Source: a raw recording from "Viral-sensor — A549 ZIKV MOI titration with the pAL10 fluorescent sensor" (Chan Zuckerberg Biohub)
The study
Live human A549 lung adenocarcinoma cells carrying a fluorescent Zika-virus sensor were filmed on a Dragonfly confocal, in an uninfected well and in wells given Zika virus at MOI 0.2, 1 or 5, with 16 fields per condition.

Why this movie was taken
It is one field of well 06, MOI 0.2, the lowest dose, in a titration made as part of a viral-sensor timelapse effort. It was not chosen for what it shows and may be uneventful. Left panel: pAL10 fluorescence (GFP readout), white. Right panel: label-free phase of the same field, one plane. From general knowledge, not the record, such sensors are anchored in the endoplasmic reticulum and move into the nucleus once cut by the viral protease. 100 frames, 30 min apart, 0 to 49.5 h after the first frame; time since infection is not recorded. 0.412 µm per pixel. Fluorescence is a projection that may miss part of the cells' depth, reduced in size, gamma 0.7, fixed contrast, and may saturate. Bleaching, drift and focus are uncorrected. Fields of one well may overlap.

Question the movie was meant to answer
Does the sensor's brightness or location, or the cells' appearance, change over time at this virus dose, and if so when and in which cells?

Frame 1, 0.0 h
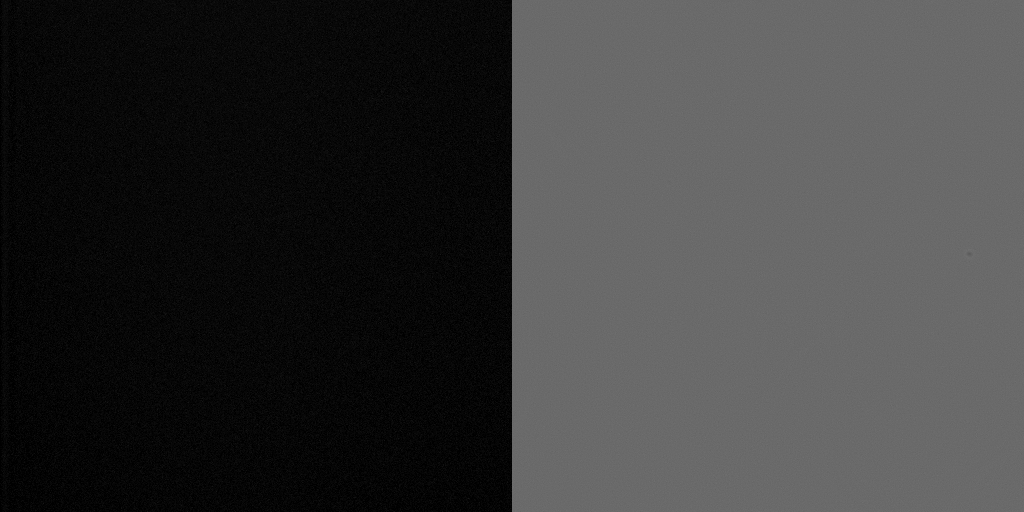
The system is a layer of A549 lung adenocarcinoma cells given Zika virus at the lowest dose, MOI 0.2. If the virus particles land at random, only about one cell in five or six should be infected at first, so any early response should appear in scattered cells, with later ones possibly reflecting spread of new virus. In other work, Zika enters by endocytosis, and its RNA is translated at the endoplasmic reticulum into one polyprotein that the viral NS2B-NS3 protease helps cut. Sensors of this kind exploit that protease: the intact reporter stays tethered to the ER, leaving the nucleus dark, and cleavage frees the fluorescent part to enter the nucleus. Nuclear signal would therefore report active viral protease, while rounding or detachment would suggest cell damage.

The cells' present state cannot be read. Neither sensor signal nor any cell outline, nucleus or border rises above the even background in fluorescence or phase. Because even unlabelled, uninfected cells should give phase contrast, this probably means the focal plane missed the layer or the frame failed, though a field empty of cells is possible. It is not evidence that the sensor is uncut or the cells uninfected, so the baseline must come from later frames.

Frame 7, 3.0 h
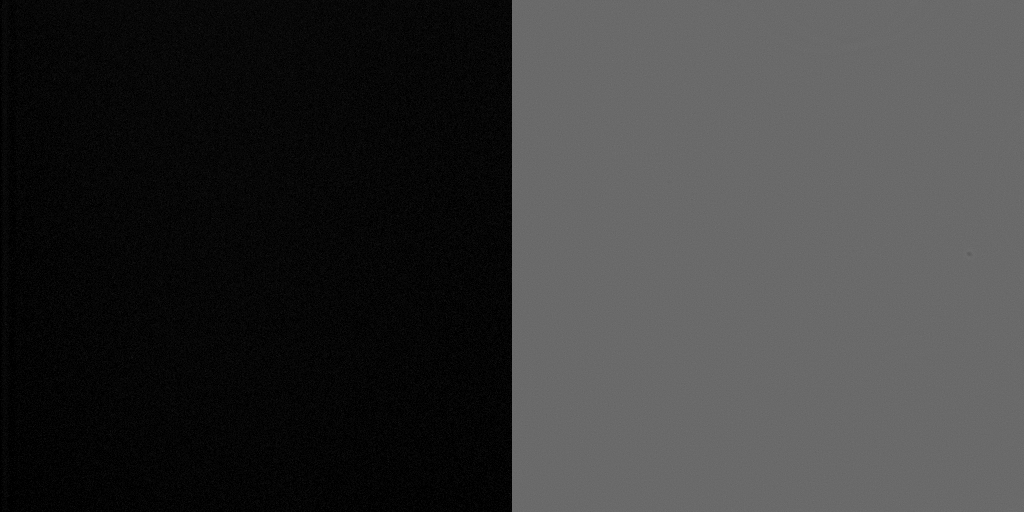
No A549 cell can be followed over these three hours, so neither infection nor health can be judged. Sensor fluorescence stays at background, and phase shows no cell edge, nucleus, division or rounding. What does change is very faint: broad circular fringes, about 80 µm across, lie in different places from one frame to the next. Fringes that wide are probably the diffraction of loose objects far from the focal plane, so material is moving somewhere in the light path, and the single failed frame I suggested earlier is unlikely. Either the plane lies away from the cells or this patch of the well holds none.

The missing signal says little about the virus. Uncut sensor marks the ER around a dark nucleus in uninfected cells filmed the same way, so a lack of cleavage alone would not explain a field without even ER signal. In dengue-infected cells a similar ER-tethered reporter began entering nuclei about 8 h after infection (PMC9640912), so three hours might show no nuclear signal even in well-focused cells, depending on the unrecorded time since infection.

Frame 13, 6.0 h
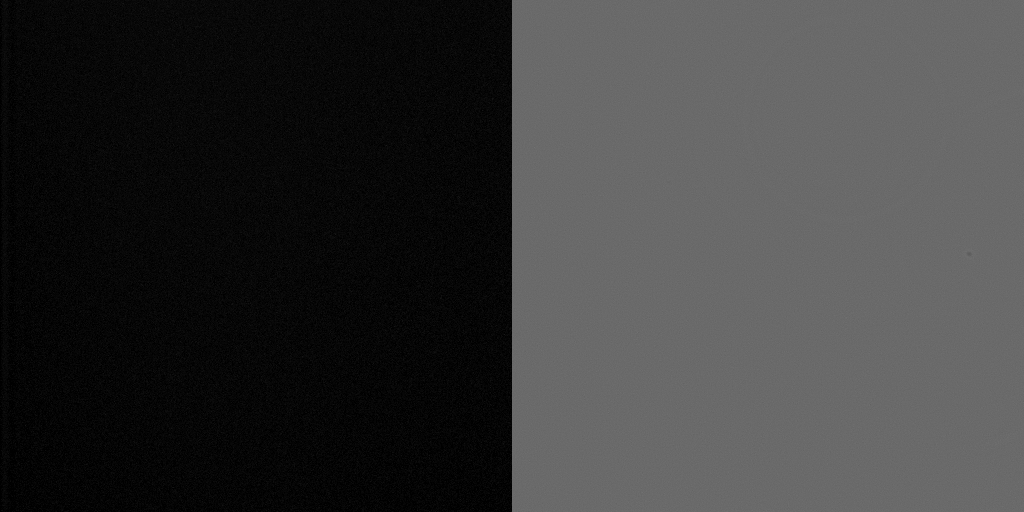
The system again shows no readable cell: no A549 outline, sensor-marked ER or lit nucleus emerges between 3 and 6 h, and sensor fluorescence stays at background. The faint long streaks in phase by 6 h are arcs of broad circular fringes, some nearly complete and about 80 µm across. They are too wide, too smooth and too changeable from frame to frame to be cells spreading or crawling in, and are better read as the diffraction of loose objects far out of focus.

This narrows the explanations less than the blankness suggests. Attached A549 cells in focus would be unmistakable, because in other fields of this well they show granular cytoplasm and sharp edges. A layer far from the plane might leave only weak, smooth shading of this kind, and the fluorescence projection may not reach it. A bare patch beneath floating material is the alternative. Virus-driven cell loss is not supported, because no cells were seen to round up or detach.

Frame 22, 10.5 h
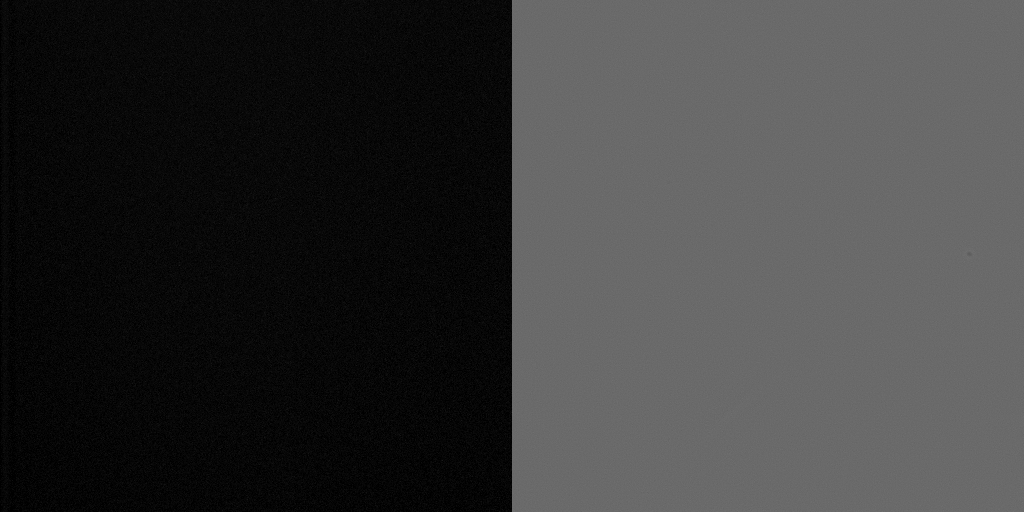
The system still shows no readable cell: no A549 outline, sensor-lit ER or bright nucleus appears between 6 and 10.5 h, and the pAL10 signal stays at background. The broad circular fringes seen at 6 h come and go, but one short, straight fringe holds nearly the same place from about 7.5 h onward. It could come from something stationary and far out of focus, and it never sharpens into a cell edge.

The longer wait adds one limited inference. If this were a bare patch beside healthy cells, neighbours would have had over ten hours to crawl in, and none has entered; A549 cells usually move slowly, though, so a wide gap could stay empty. A plane far from the layer explains the blankness equally well. Protease cleavage in infected cells could begin around now, depending on the unrecorded infection time, but with no cells to examine, the absence of nuclear sensor here is missing data and not a negative result for MOI 0.2.

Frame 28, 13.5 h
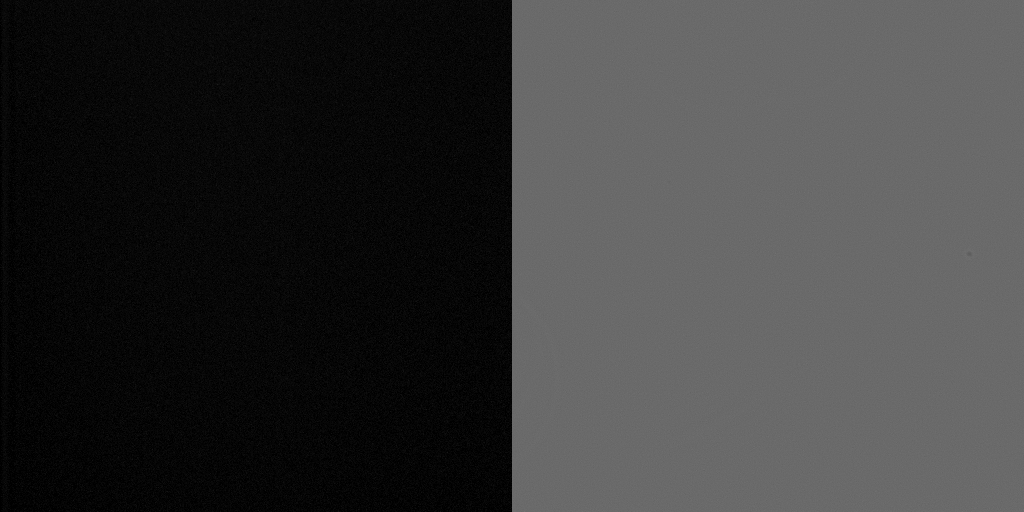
The system shows no readable change in cells from 10.5 to 13.5 h: no A549 cell enters, divides, rounds up or detaches, and pAL10 lights neither an ER network nor a nucleus. Phase holds faint passing fringes, one short fringe that stays nearly in place, and one fixed speck. The same speck sits at the same spot in other fields and wells, so it belongs to the optics or camera and is neither a cell nor a remnant of one.

One comparison now counts against a simple in-focus gap. In other fields, including others of this well, the bare ground between cells is dotted with small particles that stay in place for hours, and this field shows almost none. That makes a plane away from the well bottom more plausible, although an unusually clean bare patch cannot be excluded. In other work, cleaved reporter concentrates in the nucleus and can be easier to spot than the same protein spread over the ER, but that helps only if cells lie within the imaged depth. Whether the protease is active elsewhere in this well cannot be judged from this field.

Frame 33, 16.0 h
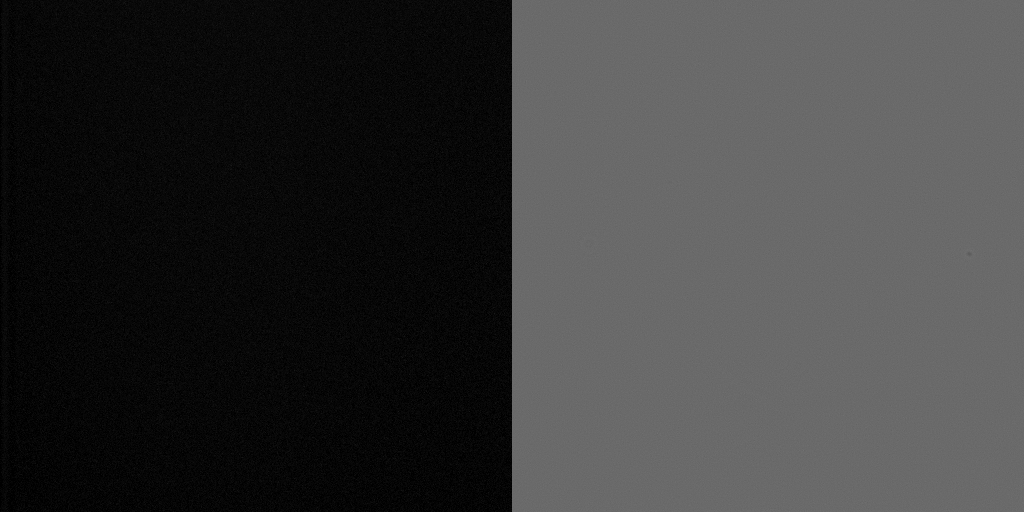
No A549 cell becomes readable from 13.5 to 16 h: pAL10 marks neither an ER network nor a nucleus, and phase reveals no cell entering, dividing, rounding or detaching. The one real event is small. A faint ringed body only a few micrometres wide appears at the field's edge at 15.5 h and is about 35 µm farther in by 16 h. That is faster than A549 cells usually crawl, so it was probably carried by the medium or slid along a surface. It is small for a whole cell and carries no detectable pAL10 signal, so debris or a cell fragment is likelier.

The longer blank stretch adds one modest inference. A549 cells usually double in about a day, so in a healthy layer many would have rounded up for mitosis by now, rising several micrometres above their flat neighbours. A plane just above the layer would probably have caught some of these. Seeing none suggests that the plane is well away from the layer or that the patch is bare, though 30-minute sampling could miss brief passages. The sensor still gives no answer about protease activity at MOI 0.2.

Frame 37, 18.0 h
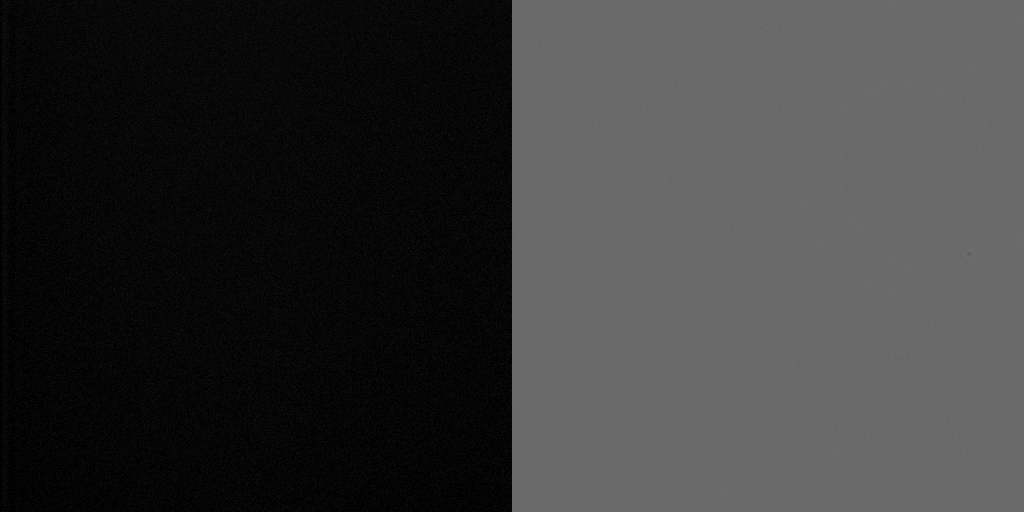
A small loose body is carried across the field between 16 and 18 h, and no attached A549 cell becomes readable. The faint ringed body seen at 16 h covers roughly 140 µm in two hours along a nearly straight path, in steps of about 20 to 45 µm. Uneven passive transport explains this better than crawling, and the body shows no spread edge or protrusion. pAL10 rises above background in neither an ER pattern nor a nucleus, and the faint flicker in fluorescence is no larger than the difference between neighbouring frames, so it does not suggest early cleavage.

By now at least 18 h separate these frames from the start of filming. If the virus was added at or before that point, a first round of Zika protein synthesis would probably be well under way in infected cells; dengue protease moved a similar reporter to half its maximum nuclear signal by about 14 h (PMC9640912). This is therefore a time when cleaved sensor might be expected in a few nuclei at MOI 0.2, but without visible cells its absence still cannot be counted as a negative result.

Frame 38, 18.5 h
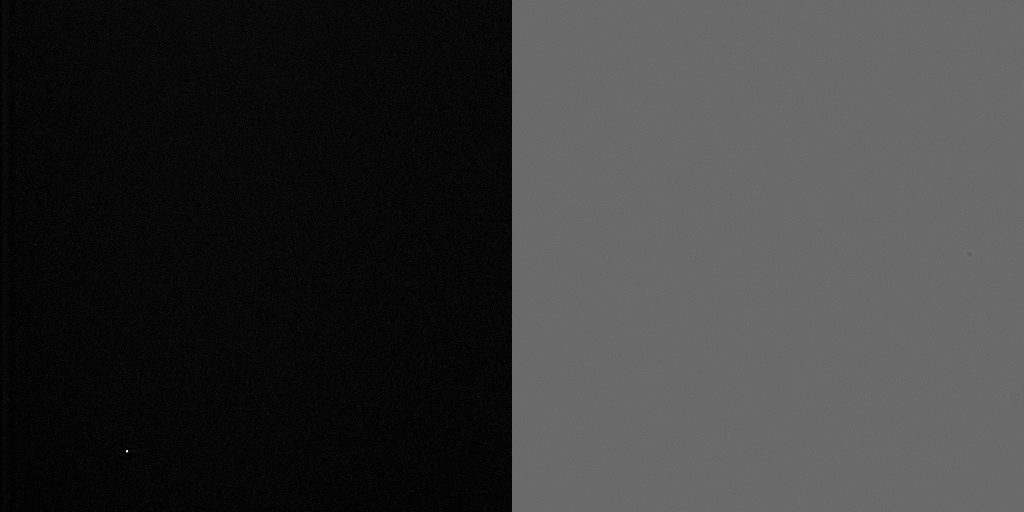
No A549 cell shows a response to the virus between 18 and 18.5 h: no ER network, nucleus or cell outline is readable. The small drifting body reaches the field's far edge, and one compact point appears in the pAL10 channel, far above background, in a field that was dark there half an hour earlier.

I would not read this point as the first infected cell. Cleaved sensor should fill a nucleus, usually 10 µm or more across in A549 cells, and normally brightens over several frames as protease accumulates. This point is only about 1 µm wide, arrives at full brightness in a single step, and has no matching cell in phase; it lies well away from the drifting body. A drifting bright particle or fragment of a dead cell could produce it, as could a stray detector hit, which a projection might retain. A later frame can test this: a fixed, growing signal would favour a cell, while disappearance would favour a passing particle or a detector event.

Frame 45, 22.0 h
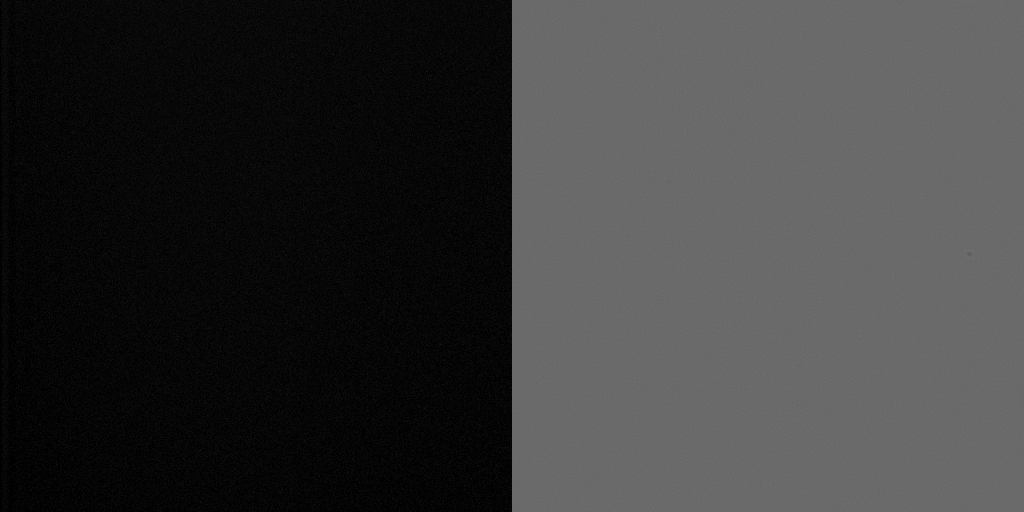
No A549 cell shows a readable response between 18.5 and 22 h, and the bright point in the pAL10 channel has failed the test set for it. The point is gone by 19 h, and a smaller one appears far from it at 19.5 h and is gone by 20 h, so neither is a nucleus filling with cleaved sensor. Freed reporter should stay in an infected cell's nucleus for hours, and even a dying cell would probably leave a larger, longer-lived signal. Two isolated single-frame points at unrelated sites fit stray detector hits best, perhaps cosmic rays, although small fluorescent debris drifting past remains possible.

Phase shows no cell entering, dividing or detaching, only faint out-of-focus fringes and the unchanged fixed speck. With no cells to score, the field still cannot tell whether Zika protease is active in this well at MOI 0.2.

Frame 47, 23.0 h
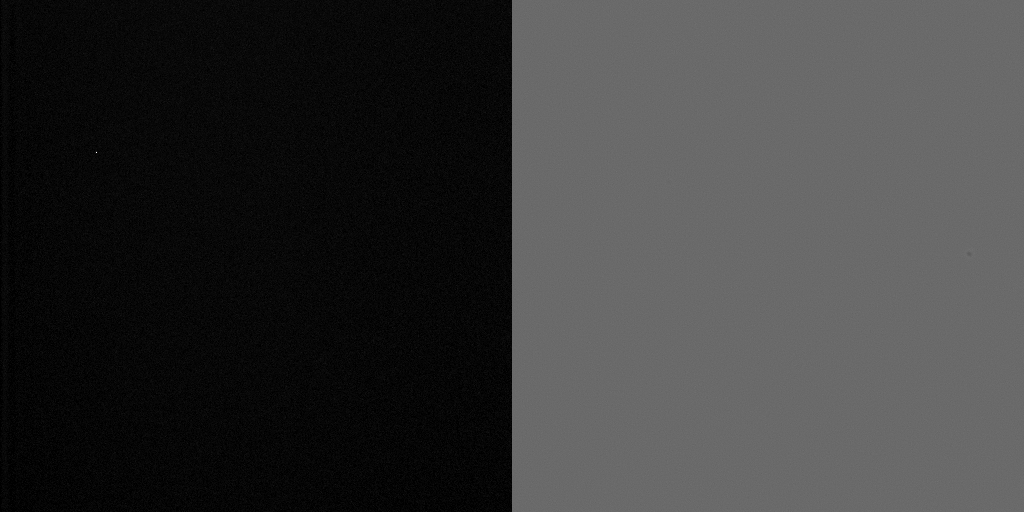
No A549 cell shows a readable response between 22 and 23 h: no cell outline, ER network or sensor-filled nucleus appears, and phase keeps only faint fringes and its fixed speck. A third isolated point appears in the pAL10 channel at 23 h, where the field was dark at 22.5 h.

I would not read this point as protease activity either. It is far smaller than an A549 nucleus and has no surrounding ER signal or matching cell in phase. Like the two before it, it appears at full brightness in one step, whereas a cell would probably brighten gradually as cleaved reporter builds up. Its persistence cannot be judged yet, but a stray detector hit or drifting debris remains likelier than an infected cell. Similar single-frame points also occur over bare ground in an uninfected well, which makes them a poor measure of infection at MOI 0.2.

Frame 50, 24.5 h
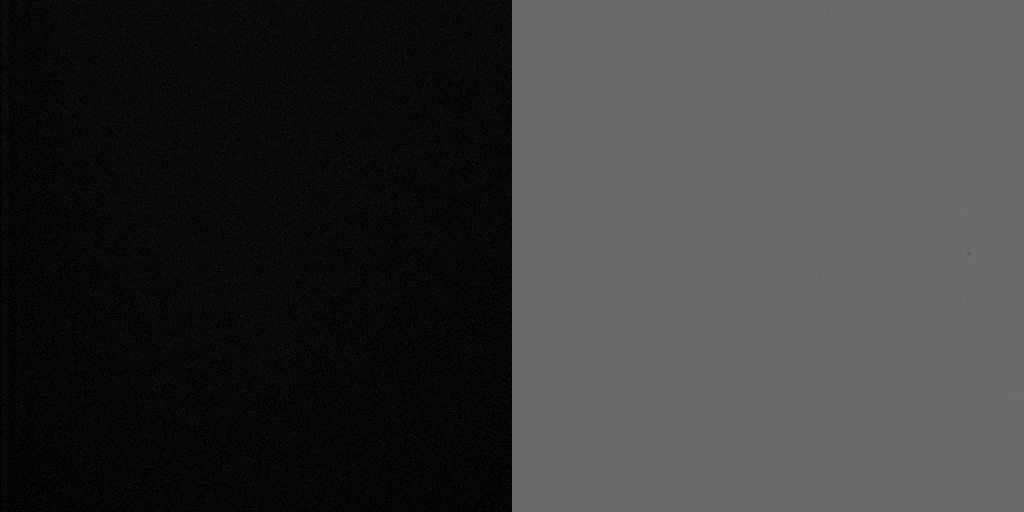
No A549 cell shows a readable response between 23 and 24.5 h: pAL10 marks neither an ER network nor a nucleus, and phase shows no cell entering, dividing or detaching around its fixed speck. The point seen at 23 h is gone by 23.5 h, so like the earlier two it lasted a single frame and was not a nucleus accumulating cleaved sensor.

About half the recording has now passed. In other work, Zika-infected cells begin releasing new virus within roughly a day, so where infection has taken hold, a second round could be starting and the infected fraction rising above the initial one in five or six. Another field of this well already has a cell with a brightly filled nucleus by this time, so the sensor and the virus work in the well. The coming hours are therefore a good time to catch cleavage at MOI 0.2, but only if cells lie within the imaged depth, and nothing here suggests that they do.

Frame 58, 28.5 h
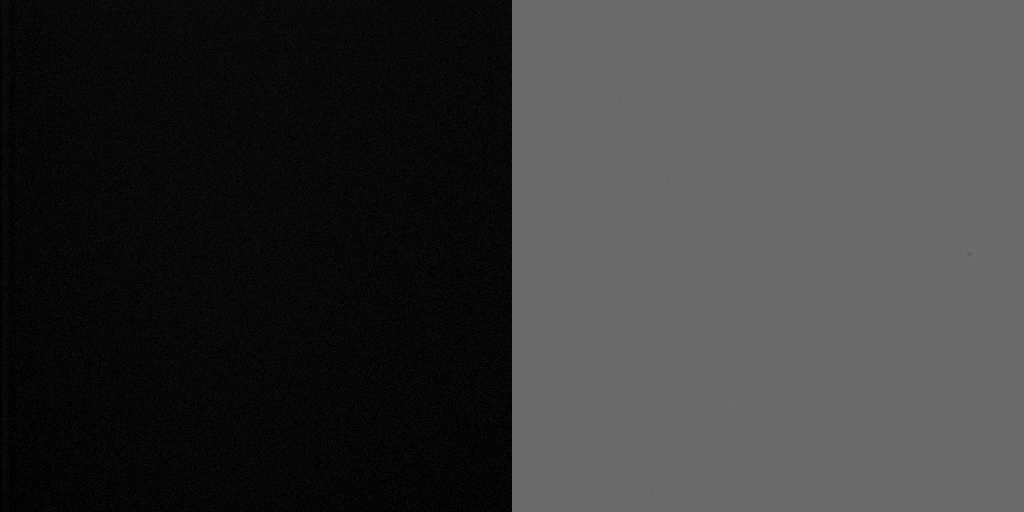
No A549 cell becomes readable between 24.5 and 28.5 h: there is neither an ER network nor a sensor-filled nucleus, and phase shows no cell entering, rounding, dividing or detaching around its fixed speck. The faint curved shading near the speck at 25 h belongs to broad circular fringes, about 80 µm across, that are gone from there by 26 h. They are probably something loose passing far out of focus and are too wide and smooth to call a cell.

A fourth isolated point appears in the pAL10 channel at 27.5 h and is gone half an hour later. It is about 1 µm wide and lies away from any visible body. Phase has a similar one-frame dark point at 25.5 h, at another site. Neither grows or persists as a nucleus collecting cleaved sensor would, so both are probably detector hits and not the start of a rising number of positive cells. If Zika is spreading elsewhere in the well, this field cannot show it, and the lack of nuclear sensor remains missing data for MOI 0.2.

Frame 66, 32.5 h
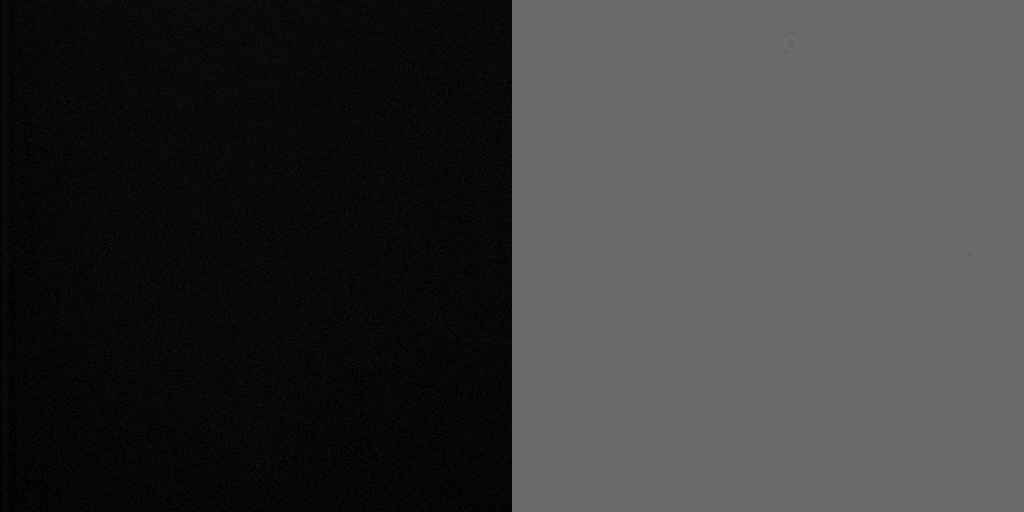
No A549 cell layer becomes readable between 28.5 and 32.5 h, but a small round body with a ringed edge drifts in. Half of its ring shows at the field's edge at 32 h, and by 32.5 h it lies about 50 µm inside. Such a fast arrival fits something carried in the medium better than a crawling cell. The body looks only several micrometres across, but defocus can distort ring size, so it could be debris, a fragment such as an apoptotic bleb, or a shrunken, detached cell.

It carries no detectable pAL10 signal, so it gives no evidence of cleaved sensor. Nor does it show virus-induced death, since uninfected cultures also shed fragments. A second, fainter particle has meanwhile stayed in place and, over many hours, sharpened from a blurred ring toward a compact dark core. A fixed object that slowly sharpens suggests that the focal plane is drifting toward it, and perhaps toward a surface. Bodies near that depth would then become easier to see, whether or not more are being shed.

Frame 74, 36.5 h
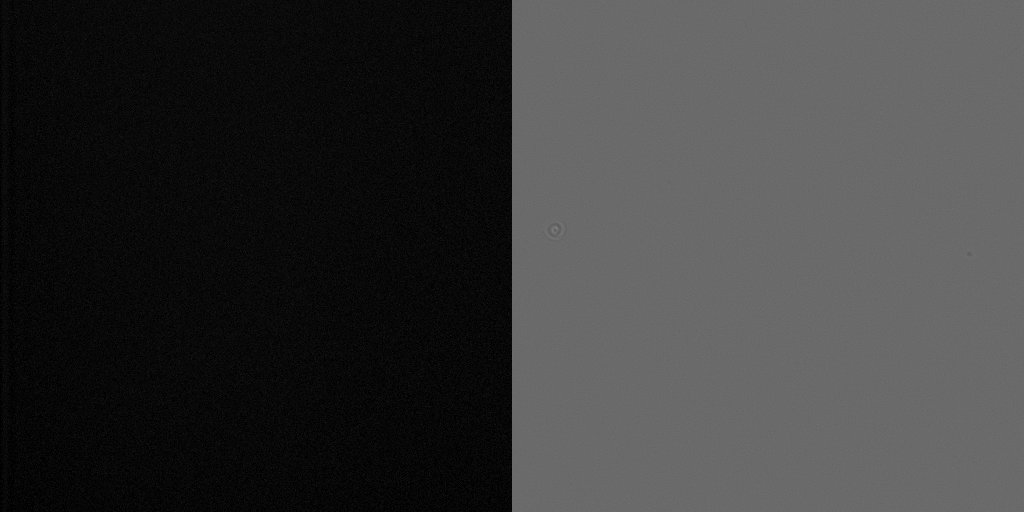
No A549 layer becomes readable, but loose material is being carried through the field. The ringed body seen at 32.5 h had moved nearly a quarter of the field's width by 33 h and was gone by 33.5 h. That is nearly 50 µm in half an hour, about the same step and direction as before and faster than A549 cells usually crawl, so it was drifting in the medium or moving passively over a surface, not settled.

A second, stronger ringed body is at the field's edge at 36 h and fully inside by 36.5 h. It could be a fragment or a shrunken, detached cell. Neither body shows pAL10 signal above background, so neither gives evidence of cleavage. Two bodies in four hours might hint at increased shedding, but ordinary turnover, currents or a shift of focus explain them as well, and virus-driven death remains unsupported.

